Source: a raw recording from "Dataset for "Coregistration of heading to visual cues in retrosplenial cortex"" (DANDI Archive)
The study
Awake mice are head-fixed under a two-photon microscope in a round, air-floated chamber with visual cues on its wall. The authors ask how retrosplenial cortex aligns the sense of heading with visual landmarks.

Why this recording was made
It is one of many sessions imaging local excitatory neurons or incoming axons while heading relative to the wall changes. Here, in male mouse SKKS100 (Slc17a7-Cre, TITL-GCaMP6s), excitatory neurons express GCaMP6s, which brightens when calcium rises with firing. A motor turns wall and floor around the mouse; the wall pattern (stars and bars) repeats every 180 degrees. The clip is from the first rotation block, lit according to the protocol. Heading starts at 151 degrees and advances about 20 degrees per second throughout; full turns end at 18.0, 35.8 and 53.6 s. One fluorescence panel, 150 frames, 0-59.6 s, about 0.4 s apart (four raw frames averaged; timed at 10 raw frames/s, though the file states about 20). Pixels 1.36 µm, field about 650 µm. Central crop, sideways motion corrected, slight smoothing, fixed contrast; focus shifts and any bleaching remain. Cue positions are not recorded; the picture may be rotated or mirrored.

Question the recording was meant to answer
How, if at all, does the activity of individual neurons relate to heading as the chamber turns?

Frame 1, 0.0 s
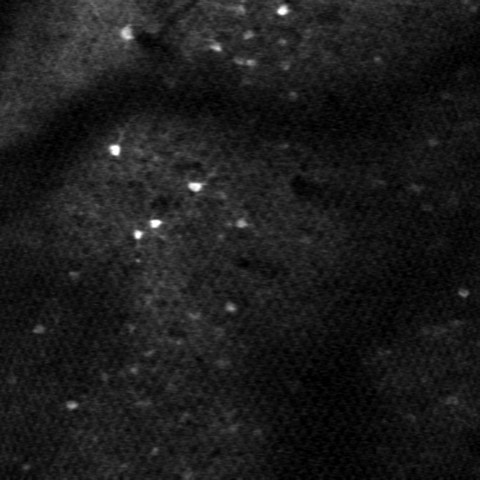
Excitatory neurons of the mouse retrosplenial cortex are seen here in a single optical plane, their cell bodies set in a haze of neuropil, the mesh of labelled dendrites and axons. The broad dark bands are probably shadows of surface blood vessels, which absorb light. In other work, this cortex combines visual input with head-direction signals from the anterior thalamus, and some of its cells fire at preferred headings. Here the head is fixed and the chamber turns, so the vestibular organs report no head rotation and the wall is the main cue to changing heading. Because the wall pattern repeats every 180 degrees, a neuron driven by one landmark view should fire twice per turn, about 9 s apart, whereas one that tells the two halves apart should fire once, about every 18 s.

At 151 degrees activity looks sparse. Four somata in the central patch and one near the edge of the field are very bright, two with a proximal dendrite visible, while most others are faint or lost in the neuropil. GCaMP6s fades over a second or more, so the bright cells may have fired just before this frame. They may also simply hold more indicator or resting calcium; one frame cannot separate these from tuning to this heading.

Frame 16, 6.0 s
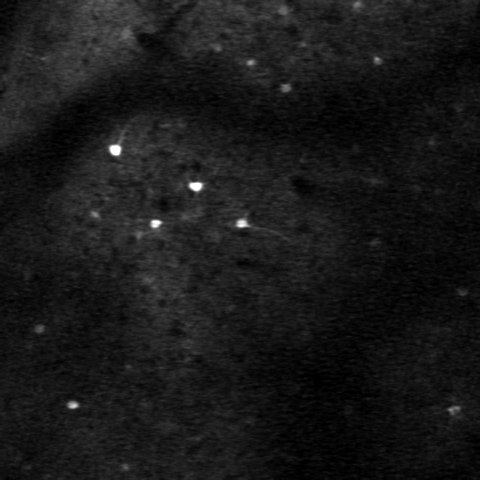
As heading turns from 151 to about 271 degrees, the set of active neurons changes. The lower of the two paired central cells, very bright until 0.8 s, falls to about half by 2 s and sinks into the neuropil by 5.6 s. That half-decay of about 2 s suits GCaMP6s after firing stops, so its first brightness was probably activity, not high resting calcium. Two bright cells beyond the vessel shadow fade too. A soma beside a vessel there flares at 1.2-1.6 s, near 180 degrees, and has largely faded by 4 s, while another appears near 231 degrees and stays visible.

One central neuron brightens with a thin process at 3.2 s, dims, then brightens again by 6 s, suggesting separate bursts rather than one smooth response to heading. Another fills its dendrite most strongly around 4 s, though its soma is too bright to grade. Two more stay bright throughout, so either they fire persistently or hold high baseline signal.

Steady neighbours argue against a large focus shift, but a small one could contribute. Less than half a turn cannot separate heading tuning from arousal or spontaneous firing.

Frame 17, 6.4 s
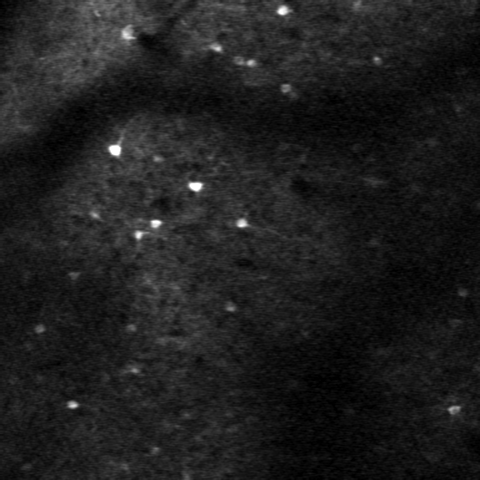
A scattered group of excitatory neurons brightens almost together between 6.0 and 6.4 s, as heading moves from about 271 to 279 degrees. The lower of the paired central cells lights up again with a short process. Several somata beyond the vessel shadow brighten in the same step, as do weaker ones across the rest of the field, about one in six of the bright cells in all, and the field including the neuropil gains about a fifth. A GCaMP6s rise this fast fits a brief burst, probably driven by input shared across the population, such as a movement, an arousal change or a visual feature coming into view.

The lower paired cell was last bright at about 151-167 degrees, so its return comes roughly 110-130 degrees later, matching neither a 180-degree landmark repeat nor a full turn. That argues against simple tuning for this cell so far.

The brightest central neurons hold steady, and the neuron with the long process dims only as it would while its calcium clears. With many cells rising and none falling sharply, a focus shift is unlikely to be the main cause. Gradual decay would favour real firing.

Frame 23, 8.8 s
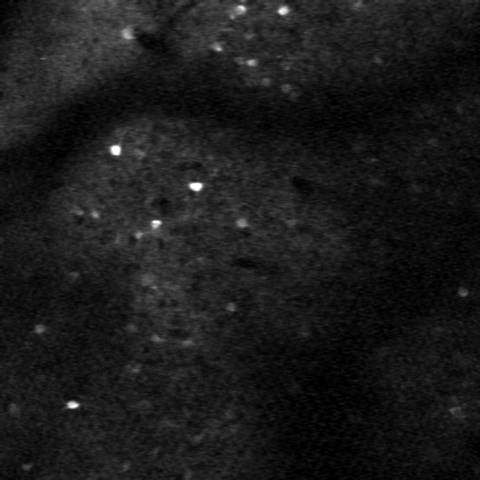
The burst is dying away, and its slow decay supports real firing over a focus shift. The lower paired cell and its short process dim steadily from 6.4 to 8.8 s, as GCaMP6s does once spiking stops, while the upper partner stays bright. The neuron to their side with a long process fades too, and so does the cell near the far edge.

Other neurons come on at different times. A soma next to the bright neuron at the edge of the vessel shadow lights by 6.8 s and then wanes. On the other side of the pair from the long-process cell, a dark soma beside a steadier neighbour lights at 7.2-8.0 s, near 296-311 degrees, then fades. Beyond the vessel shadow, a faint cell brightens at about 7.2 s, near 296 degrees, and is still bright at 328. This staggered recruitment could reflect different preferred headings, but spontaneous firing would look similar in one pass. Interference at 7.2-7.6 s makes neuropil changes there unreliable.

The chamber is now nearly 180 degrees from its start, so the starting wall view is about to repeat. The lower paired cell has not yet refired; a landmark-view response should appear within about a second.

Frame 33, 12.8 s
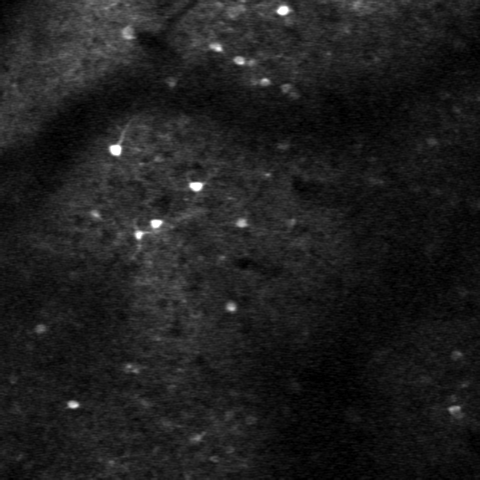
The half-turn test fails for the lower paired neuron: it stays dim as the starting wall view repeats at about 9.0-9.8 s. It brightens only by 10.8 s, near 8 degrees, then much more by 12.8 s, near 48 degrees, when calcium fills its processes. With its earlier bursts, it has now fired at several unrelated headings, so simple tuning looks unlikely.

Its upper partner fades until about 12 s, then recovers sharply beside it, so its earlier steadiness was not fixed baseline signal. At 10.8 s one partner rises while the other falls, which argues against a focus shift.

Several cells beyond and within the vessel shadow also come on by 10.8 s, including one next to a waning neighbour. By 12.8 s a constantly bright central neuron shows its dendrite clearly, probably from renewed firing. Such clustered recruitment suggests shared drive, perhaps movement or arousal, but heading could still contribute; a second full turn is needed to tell.

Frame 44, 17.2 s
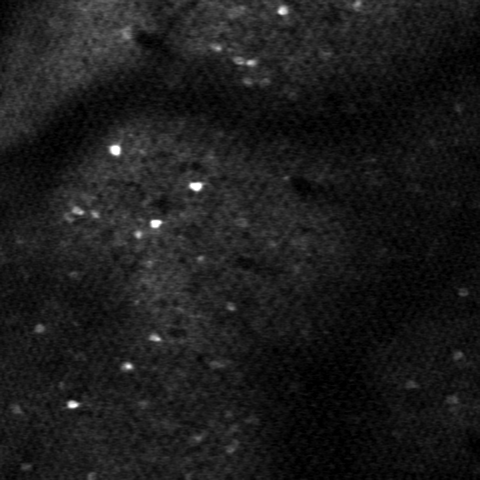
The active set turns over: neurons from the 12.8 s burst decay while a different group comes on between about 96 and 120 degrees. The lower paired cell and its processes fade until about 15 s and then regain only a little, and a soma to the side of the pair fades too, while the upper partner stays bright. The dendrite of another bright neuron stays visible until 15.2 s and is much weaker by 16.4 s, so its calcium is probably falling even though its soma is too bright to grade.

On the far side of the pair, the outer of two adjacent somata lights at 15.2 s, peaks at 16.0 s and wanes by 17.2 s, while its neighbour changes little. It also fired at 7.2-8.0 s, near 296-311 degrees, so its new peak near 111 comes about half a turn later, as a response to a repeating wall view would. By 16.4 s, two cells beyond the vessel shadow brighten next to fading neighbours, and two lower-field somata come on by 16.8 s. Opposite changes in neighbours argue against a focus shift.

The 6.4 s burst has its half-turn match near 15.2 s, yet the lower paired cell barely responds. Two matched responses could still be chance; passes near 24-25 and 33-34 s can test the outer soma.

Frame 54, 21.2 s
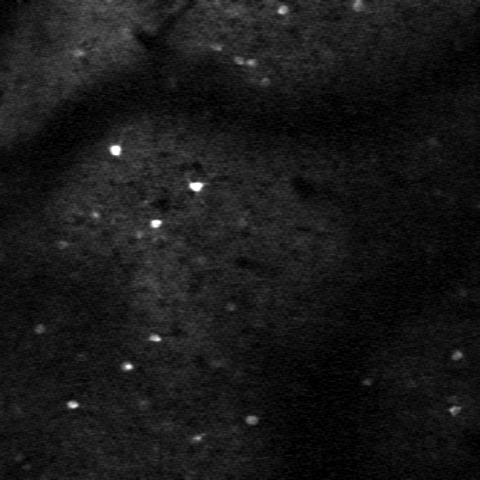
The second turn begins by recruiting neurons again, and the lower paired neuron now brightens near a heading where it was bright before. It rises by 18.0 s, dips, is brightest at 18.8-19.2 s (about 171-179 degrees) with a short process, and has nearly faded by 21.2 s. This loosely matches its opening activity at 151-167 degrees, so heading could still contribute, but the response is weaker and the cell has also fired at unrelated headings.

Other cells join in sequence. Two far from the pair appear by 18.0 s and persist, and one beyond the vessel shadow fills a long process at 18.4-19.2 s before fading. Two lower-field somata fire strongly, one from 18.0 s and the other at 19.2-19.6 s. The neuron nearest the shadow shows its dendrite most clearly around 19.2 s, probably from renewed spiking. The outer soma that peaked at 16 s finishes decaying by about 20 s.

The neuropil also rises at 19.2 s and falls by 21.2 s. Shared arousal or movement, or a small focus change, could therefore enhance some of these responses.

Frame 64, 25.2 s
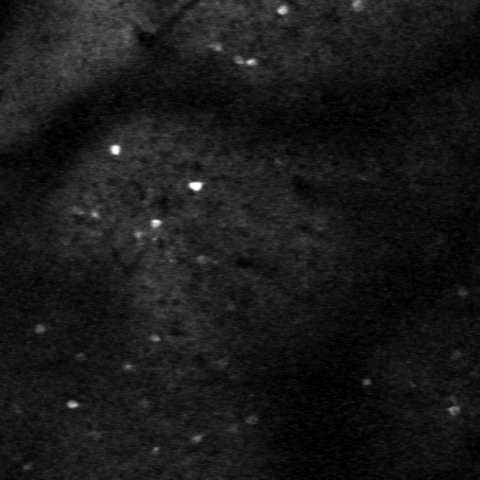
The burst of 6.4 s does not recur as a population event when the same heading (about 279 degrees) returns near 24.2 s. That favours a passing shared drive, such as movement or arousal, over heading as its cause. One of two adjacent somata beyond the vessel shadow does brighten, peaking at 23.6-24.0 s, so individual cells could still be tuned.

The outer soma to the side of the pair fires again at 22.8-23.6 s, near 251-267 degrees. It peaked near 303 one turn ago and near 111 half a turn ago, so its bursts have followed the wall at roughly half-turn spacing, though each came somewhat early. It is the best candidate so far for a landmark-view response.

The bright neuron nearest the shadow fills its dendrite modestly at 22.0-22.4 s (about 231-240 degrees), and the dendrite then fades by 25.2 s. Dendrites were also clear in this cell near 4 and 12.8 s, one turn and half a turn earlier, but near 15 and 19 s as well, which weakens a simple repeating-view account. Beside the upper partner, the lower paired cell flares with a short process at 22.0 s and wanes by 23.2 s. Staggered firing explains this mix better than one focus shift.

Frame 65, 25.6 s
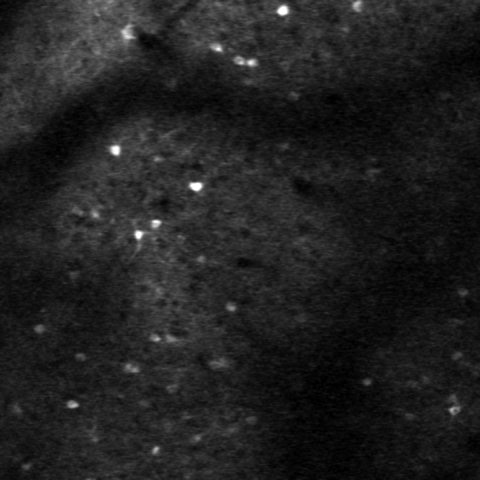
Another fast, near-synchronous rise sweeps the population between 25.2 and 25.6 s, near 305 degrees. The lower paired neuron goes from faint to very bright and fills a descending process, while its upper partner changes little. A soma beside the vessel, in a patch with no bright cell just before, lights up, its neighbours beyond the shadow strengthen, and several weak somata emerge across the lower field as the neuropil rises. About a fifth of the bright cells join, and the field as a whole gains nearly 30%, the largest step of this kind so far.

This resembles the 6.4 s burst but comes nearly 30 degrees later in the turn, so the previous note's case against heading is weaker: a loosely timed response is possible. The lower paired cell's bursts at many other headings still favour shared drive, probably arousal or movement.

No bright cell falls sharply in this step, and the unlabelled dark spots in the neuropil keep their pattern, so a focus shift is unlikely to explain the burst. Slow fading of the newly bright cells would support real firing.

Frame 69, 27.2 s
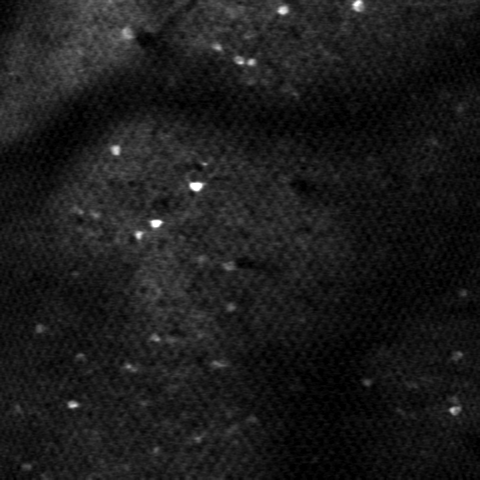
The 25.2-25.6 s burst subsides gradually, which supports real firing in at least its strongest participant. The lower paired neuron dims step by step to 27.2 s and its descending process is lost by about 26.8 s, as expected when GCaMP6s calcium clears after spiking. The soma beside the vessel fades similarly, and the weak somata and neuropil of the lower field dim too.

The bright neuron nearest the vessel shadow now fades as well, falling steadily from 26.0 to 27.2 s after staying too bright to grade since the start. Its other bright neighbours hold or rise, so much of its earlier brightness was probably sustained firing rather than a fixed baseline.

Other neurons join late. The upper partner brightens sharply between 26.0 and 26.4 s, near 320 degrees, and stays bright while its neighbour falls, so the pair again acts independently. A soma beside a small dark gap, probably a vessel, appears at 26.4 s and persists; a small focus shift could contribute to its onset.

These onsets could reflect heading or spontaneous firing. Recurrence near 35 s would suit a repeated landmark view; recurrence only near 44 s would suit once-per-turn tuning.

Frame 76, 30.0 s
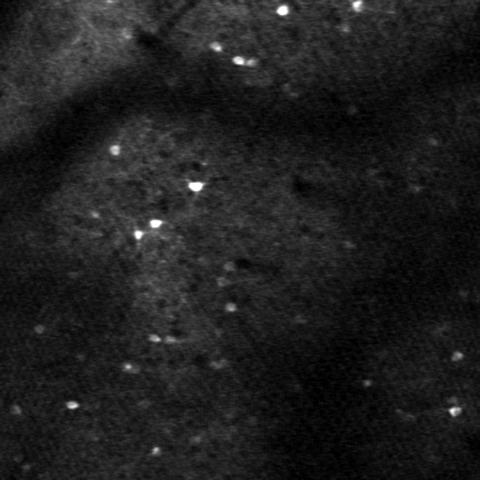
Another cluster of excitatory neurons becomes active as heading moves from about 339 to 35 degrees, and the lower paired neuron joins it. That cell's previous burst decays until 28.8 s; it recovers slightly at 29.2 s, then brightens sharply by 29.6 s, near 26 degrees, while its partner stays bright. One turn earlier it rose between about 8 and 48 degrees, so this is a loose once-per-turn match. Its bursts at other headings still argue against exclusive tuning to this one.

Beyond the vessel shadow, one of two adjacent somata and another nearby strengthen by 29.2-29.6 s; the other member of the pair weakens until 29.2 s and recovers only by 30.0 s. A lower-field soma beside a steadier neighbour also comes on by 29.6-30.0 s, as does the neuropil. The neuron nearest the shadow, by contrast, has sunk to roughly half its former signal and gains only slightly. Such clustering suggests shared drive, probably arousal or movement. The differing changes argue against focus alone, although interference until about 29.2 s hid fine processes, so their appearance at 30.0 s is weak evidence of firing.

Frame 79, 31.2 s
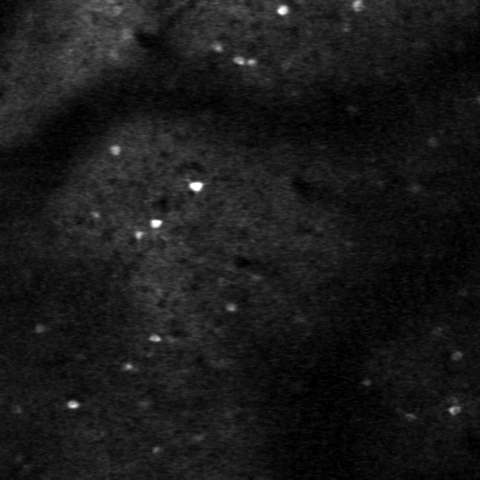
The 29-30 s cluster is now decaying, and no comparable group replaces it as heading moves from about 35 to 59 degrees. The lower paired neuron dims step by step from 30.0 to 31.2 s while its upper partner stays very bright, as expected if its spiking has stopped and GCaMP6s calcium is clearing. Beyond the vessel shadow, the brighter of two adjacent somata fades toward its steadier neighbour but still outshines it. Several lower-field and far-edge somata also weaken, along with the neuropil.

The half-turn test for the neuron nearest the shadow is negative: its soma sinks further, to about half its earlier signal, and no dendrite fills near 51-59 degrees. That weakens the repeating-landmark idea for this cell, although a late rise remains possible.

Fibres beyond the shadow lose definition as the neuropil dims, and the soma beside the small dark gap fades nearly to background by 31.2 s. Both follow the general decline, so clearing calcium is the simplest reading, though a slight focus drift cannot be excluded.

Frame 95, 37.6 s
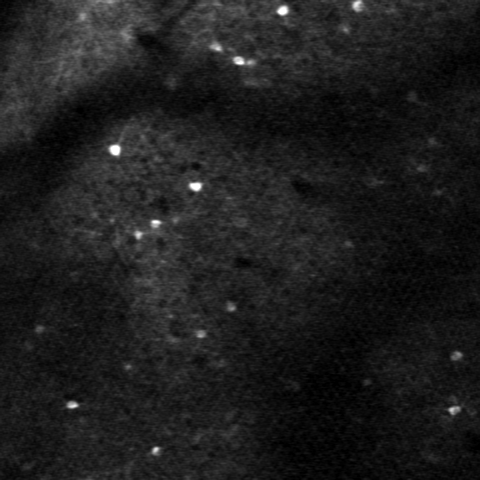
The population falls quiet from 31.2 to 33.2 s as earlier calcium clears, then the neuron at the edge of the vessel shadow, dimmed since about 27 s, fires strongly. Between 33.2 and 34.4 s (about 99-123 degrees) it goes from moderately bright to very bright and fills a dendrite reaching toward the shadow. The dendrite fades but is still visible at 37.6 s, so the cell probably kept spiking or its initial calcium load was large. Its fall and return show that its high signal is not a fixed baseline.

The lower paired cell brightens in the same step, along with the neuropil, while its upper partner dims; the pair then reverses by 35.6 s, arguing against focus alone. The outer soma that peaked at 15.2-16 s does not return at that heading, which weakens once-per-turn tuning to it.

By 37.6 s (about 187 degrees) the lower paired cell is up again, as are one of the adjacent somata beyond the shadow and a lower-field soma. This is its third activity near 150-190 degrees in as many turns, so a loose heading bias remains possible, though its burst at 34.0 s shows it is not selective.

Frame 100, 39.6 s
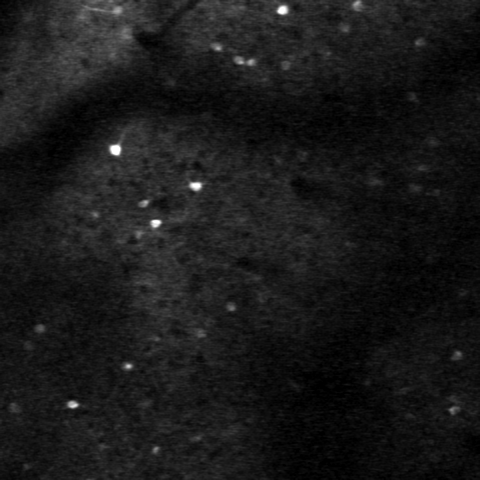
The population turns over again: the group active at 37.6 s decays while other neurons come on as heading moves from about 187 to 227 degrees. The lower paired cell dims, most clearly after 38.4 s, while its partner stays bright from 38.0 s. One of the adjacent somata beyond the shadow falls to its neighbour's level, and a lower-field soma also fades, as expected when calcium clears.

Another lower-field neuron brightens by 38.4 s and stays bright. Beyond the shadow, a cell reveals a long, straight process at 39.2 s and its soma more clearly at 39.6 s, probably from a new burst. A soma beside a dark gap about 30 µm from the upper partner appears abruptly at 38.8 s, near 213 degrees, peaks at 39.2 s and starts to fade. It is a different cell from the gap soma of 26.4 s, which lies about 140 µm away, so it says nothing about that cell's tuning. Its fast rise and slower decline fit a real burst.

The shadow-edge neuron keeps its dendrite visible, slightly clearer at 38.0-38.4 s, suggesting continued spiking. A fresh rise near 40 s would match its 22 s burst one turn earlier.

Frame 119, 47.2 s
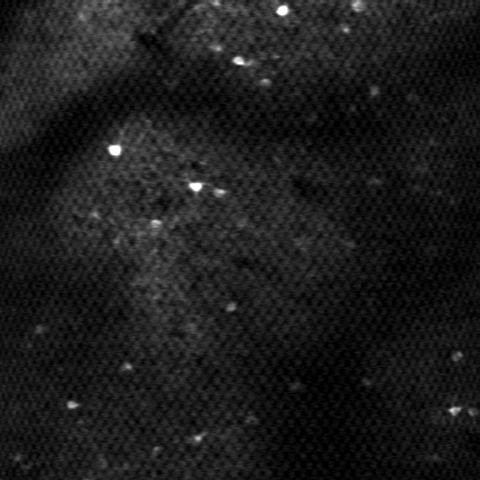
Firing moves to a different set of neurons as heading runs from about 227 to 20 degrees. The lower paired cell brightens by 40.8 s, near 251 degrees, roughly one turn after its 22 s burst, then fades by 43.2 s. The outer soma to the side of the pair flares at 41.2-42.0 s, near 262-279 degrees, about one turn after its burst near 251-267, and one of the adjacent somata beyond the shadow peaks at the same time, again as it did a turn earlier. These are the clearest once-per-turn matches so far.

The upper partner dims by 43.2 s and stays weak. It came on near 320 degrees last turn but misses its repeat near 44 s, weakening once-per-turn tuning. The gap soma of 26.4 s does return at 44.8 s, near 336 degrees, but faintly.

A soma next to the brightest central cell flares from 43.6 s, peaks at 44.8 s (about 332 degrees), then decays gradually to 47.2 s. The other adjacent soma beyond the shadow also rises and stays bright, as near 8 and 26 degrees in earlier turns, though activity at 37.6 s argues against selectivity.

The shadow-edge neuron shows no clear new burst near 40 s; its dendrite fades by 43.2 s and partly returns by 44.0 s. Several bright somata dim together at 43.2 s, so a brief focus shift may contribute.

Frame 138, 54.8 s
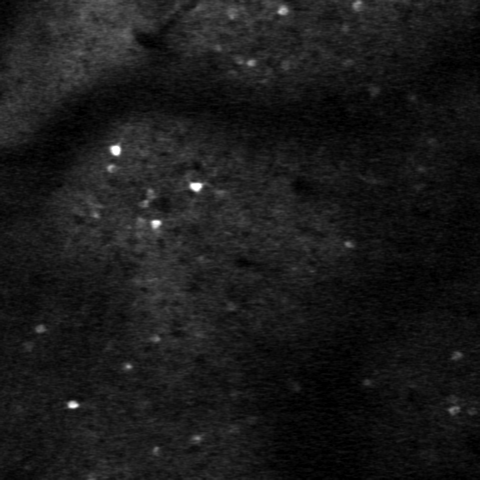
Activity passes through the retrosplenial population again as heading goes from about 20 to 175 degrees. The upper partner brightens sharply at 47.6 s, near 33 degrees. A neuron about 60 µm from the pair, dark until now, flares in the next frame, peaks at 48.4 s and falls to half by about 50.5 s, as GCaMP6s does after one burst. The lower paired cell itself shows only a weak rise at 47.6 s. That still falls near the 26-48 degrees where it fired in two earlier turns, but at under half the strength, so the heading bias is weak. It then stays dark, and its 150-190 degree activity has not recurred by 54.8 s, so that match fails this turn unless it fires late.

The shadow-edge neuron's dendrite is clearest near 50.8 s (98 degrees), roughly one turn after its 34 s burst, but the saturated soma cannot confirm new spiking.

Beyond the shadow, one adjacent soma decays while its neighbour becomes the brighter by 53.6 s, arguing against focus alone. A new soma appears beside the shadow-edge neuron by 53.6 s. The soma beside the central dark gap that fired near 213 degrees last turn returns at 54.0 s, near 160, suggesting spontaneous or arousal-linked firing, and a second soma at that gap starts to rise by 54.8 s.

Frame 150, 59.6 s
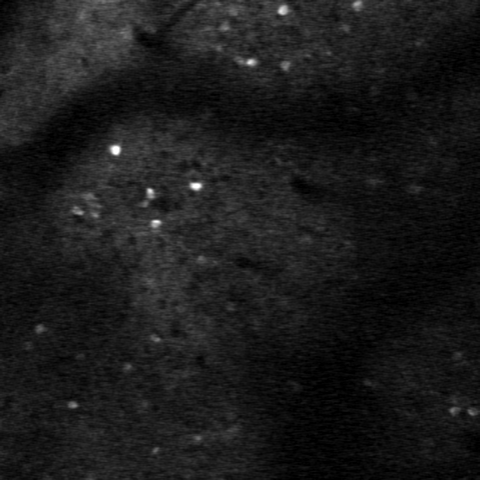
A central neuron that had been dark all recording fires one strong burst, and the last neurons to brighten lie elsewhere. The soma, at the edge of the central dark gap about 40 µm from the upper partner, rises between 54.8 and 55.2 s, near 175-187 degrees, stays bright to about 57.6 s, then fades as GCaMP6s does. It is not a member of the central pair: the upper partner stays in place beside it, and the lower cell remains dark as 150-190 degrees passes, ending its run of loose matches there.

The soma beside the shadow-edge neuron brightens again near 57 s and decays away by 59.6 s, and a bright lower-field cell also dims. Beyond the shadow, one of the adjacent somata recovers by 58.0 s (239 degrees), near where it brightened in the two previous turns, and another neuron joins by 58.8 s. The outer soma to the side of the pair rises from 58.4 s, near 250 degrees, its third successive turn of firing between about 250 and 280. The shadow-edge dendrite only flickers, so it adds no firm match.

After 3.3 turns, a few neurons show loose heading biases at most, and picking the best of a hundred cells will find some by chance. Much firing looks spontaneous or arousal-linked; weak tuning would need traces averaged over many turns.

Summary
Retrosplenial excitatory neurons receive visual and, in other work, head-direction input; here GCaMP6s reports their firing as calcium that rises fast and halves in about 2-3 s. Activity was sparse, changing membership within seconds while the wall turned 3.3 times. The lower paired neuron was bright at 0 s, fired repeatedly until about 43 s, filling its processes at 12.8 s and 25.6 s, then gave only one weak rise at 47.6 s. Its upper partner often behaved independently. Many cells brightened together at 6.0-6.4 s and 25.2-25.6 s, then mostly decayed gradually, suggesting real firing driven by shared input, perhaps arousal or movement. The shadow-edge neuron, very bright at first, faded from about 25 s, stayed dim to 33.6 s and fired again by 34.4 s. A previously dark central neuron fired at 54.8-55.2 s, and scattered late onsets closed the recording. A few somata stayed bright throughout, from sustained firing or high baseline. In the two largest bursts many cells rose and none fell sharply, which argues against focus shifts as the main cause.

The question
The movie answers this partly, and weakly. It argues against sharp, exclusive heading tuning in the lower paired neuron, which is bright at 151, 48, 305 and 187 degrees (0, 12.8, 25.6, 37.6 s), stayed dim when its starting wall view repeated at 9.0-9.8 s, and was silent when 150-190 degrees returned near 54-55 s. Its activity near 26-48 degrees recurred in three turns (12.8, 29.6 s, weakly at 47.6 s). The best individual candidate is a soma to the side of the pair, which fired near 250-310 degrees in all four turns and once half a turn away, at 16 s. Across about 110-130 bright spots, however, activity repeated from turn to turn no better than when each turn was shuffled in heading (p about 0.4). Repetition every half turn was slightly above shuffle (mean correlation about 0.05, p about 0.01-0.02) but did not stand out in another session from this mouse, so it is only a hint of a response to the repeating wall. In rats, some retrosplenial cells that experienced a two-fold symmetric enclosure do fire in two opposite directions (PMC6055052). Calcium decay smears heading, and three turns cannot exclude weaker or rarer tuning.

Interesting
1. The two adjacent somata beyond the vessel shadow trade dominance: one is brighter at 0, 25.6 and 59.6 s, the other at 12.8 and 37.6 s. Over the minute their signals are almost uncorrelated (r about -0.1), which suits different inputs better than direct competition. Small depth shifts could favour either cell; volumetric imaging with a calcium-independent label would test this.

2. Many neurons and the neuropil brighten together near 6.4 and 25.6 s. I am fairly confident of shared recruitment, less so of its cause. Similar steps occur in another mouse of this dataset while its chamber stands still, so wall motion is not required. Pupil, face and running recordings, compared with a stationary wall and darkness, could separate arousal, movement and vision.

3. The shadow-edge soma is very bright for most of the minute, yet it drops to about half from roughly 27 to 33 s and then refires, and its dendrite is obvious at 4, 12.8 and 34.4 s but not at 25.6 or 59.6 s. Its high signal is therefore probably sustained firing in long episodes rather than a fixed baseline. Unsaturated imaging and targeted electrical recording would show how fast it fires.

